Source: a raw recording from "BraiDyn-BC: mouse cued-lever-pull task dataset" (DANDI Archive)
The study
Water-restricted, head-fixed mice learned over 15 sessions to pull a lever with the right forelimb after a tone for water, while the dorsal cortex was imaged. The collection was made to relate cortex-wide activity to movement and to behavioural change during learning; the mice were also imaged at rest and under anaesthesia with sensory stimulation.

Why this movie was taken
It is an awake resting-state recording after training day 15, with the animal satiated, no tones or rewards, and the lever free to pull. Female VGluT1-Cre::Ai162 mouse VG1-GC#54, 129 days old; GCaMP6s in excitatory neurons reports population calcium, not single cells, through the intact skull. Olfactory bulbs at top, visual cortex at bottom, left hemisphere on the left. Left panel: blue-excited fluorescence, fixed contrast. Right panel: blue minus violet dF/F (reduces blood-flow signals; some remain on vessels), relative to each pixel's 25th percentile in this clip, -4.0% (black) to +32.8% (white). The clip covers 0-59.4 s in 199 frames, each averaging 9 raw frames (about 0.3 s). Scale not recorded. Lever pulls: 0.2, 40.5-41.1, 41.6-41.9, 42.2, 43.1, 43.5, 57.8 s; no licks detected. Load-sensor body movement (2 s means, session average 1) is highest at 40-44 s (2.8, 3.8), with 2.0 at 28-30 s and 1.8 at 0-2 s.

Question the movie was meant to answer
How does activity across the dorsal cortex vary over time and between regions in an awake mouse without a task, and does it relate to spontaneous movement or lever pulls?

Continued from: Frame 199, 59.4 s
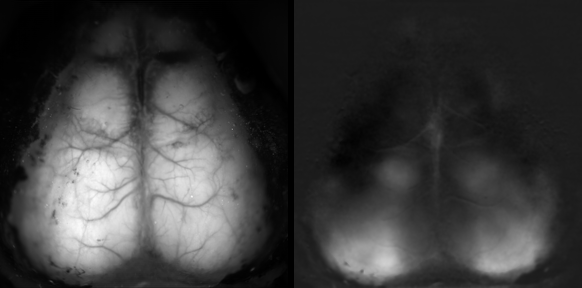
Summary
Excitatory cortical neurons fire in linked regional networks, probably coordinated by thalamic loops, callosal fibres and arousal, and GCaMP6s reports their summed calcium with a slow decay. The mouse begins in a bout centred on paired parietal, probably limb and trunk somatosensory, cortex (0 s), which fades by about 7 s. Brief states follow: visual-dominated volleys jump up within 0.3 s at 11.1, 16.5 and 22.5 s, and a frontal-favouring one comes at 21.0 s. A bout begins in left visual cortex by 28.2 s and builds in the parietal patches to the clip's strongest, at 29.1 s. Frontal-lateral cortex surges at 33.0-33.3 s, and visual cortex at 39.6 s, just before the 40.5 s pull. Parietal and lateral cortex dominate the longest bout, to about 45 s, with a left-hemisphere bias. A frontal-lateral burst (48.3 s), a strong visual volley (50.7 s) and two more frontal-lateral bouts (52.8 and 55.5 s) follow. A frontal-parietal-visual sequence surrounds the 57.8 s pull.

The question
Largely answered for this minute. Activity varies within 0.3 s and differs between regions: visual, anterolateral and parietal networks take turns. It is mostly bilateral (left-right correlation 0.94-0.98 in most regions, 0.87-0.90 in visual cortex and the posterolateral band); earlier work likewise found monocular visual cortex less bilateral (PMC6510533). Over 2 s bins, parietal and bulb calcium follow body movement (r about 0.8 and 0.87), visual less (0.55) and anterolateral least (0.36). This rests mainly on three episodes, 0, 28-30 and 40-44 s; a satiated resting mouse from the same study also shows the parietal link (r about 0.9). Weak parietal firing can occur with little listed movement (50.1 s). Pulls have no single signature: a broad rise at 40.5 s, a sequence around 57.8 s. Large states without pulls (11.1, 16.5, 22.5, 39.6, 50.7 s) show that pulls are unnecessary. Few, clustered pulls and 2 s movement averages prevent causal claims. In-plane brain shift is too small to create these events, but blood correction may prolong the ends of the largest bouts.

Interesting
1. Visual and anterolateral cortex often take opposite states: visual high with frontal-lateral low at 39.6 s, the reverse at 14.4 and 33.0 s. Yet they rise together at 16.5, 22.5 and 31.5 s, and over the clip their calcium is almost uncorrelated (r about 0.1). They therefore look like separable networks rather than steady rivals. Several dips come without signs of extra blood, so reduced firing is likely there, but inhibition is not shown. Long-session analysis with inhibitory-neuron imaging would test it.

2. Left visual cortex fires before the bilateral events at 11.1, 16.5, 22.5 and 28.2 s, but not at 39.6 s, and the right lateral part precedes the 50.7 s volley. Local priming, callosal spread or unequal visual input could explain this. My confidence is moderate for the early leads and low for their cause. Faster imaging in darkness, eye tracking and callosal silencing would separate these.

3. The olfactory bulbs brighten with movement bouts, roughly in step with parietal cortex or about 0.3 s behind, and sometimes peak as a bout fades (1.2-1.5, 29.7, 56.1 s). Sniffing that accompanies movement or arousal is a plausible source. The link with movement is clear here, but the lag is small and absent after 22.5 and 31.8 s. Recording breathing and pupil, and repeating with nasal airflow blocked, would test it.

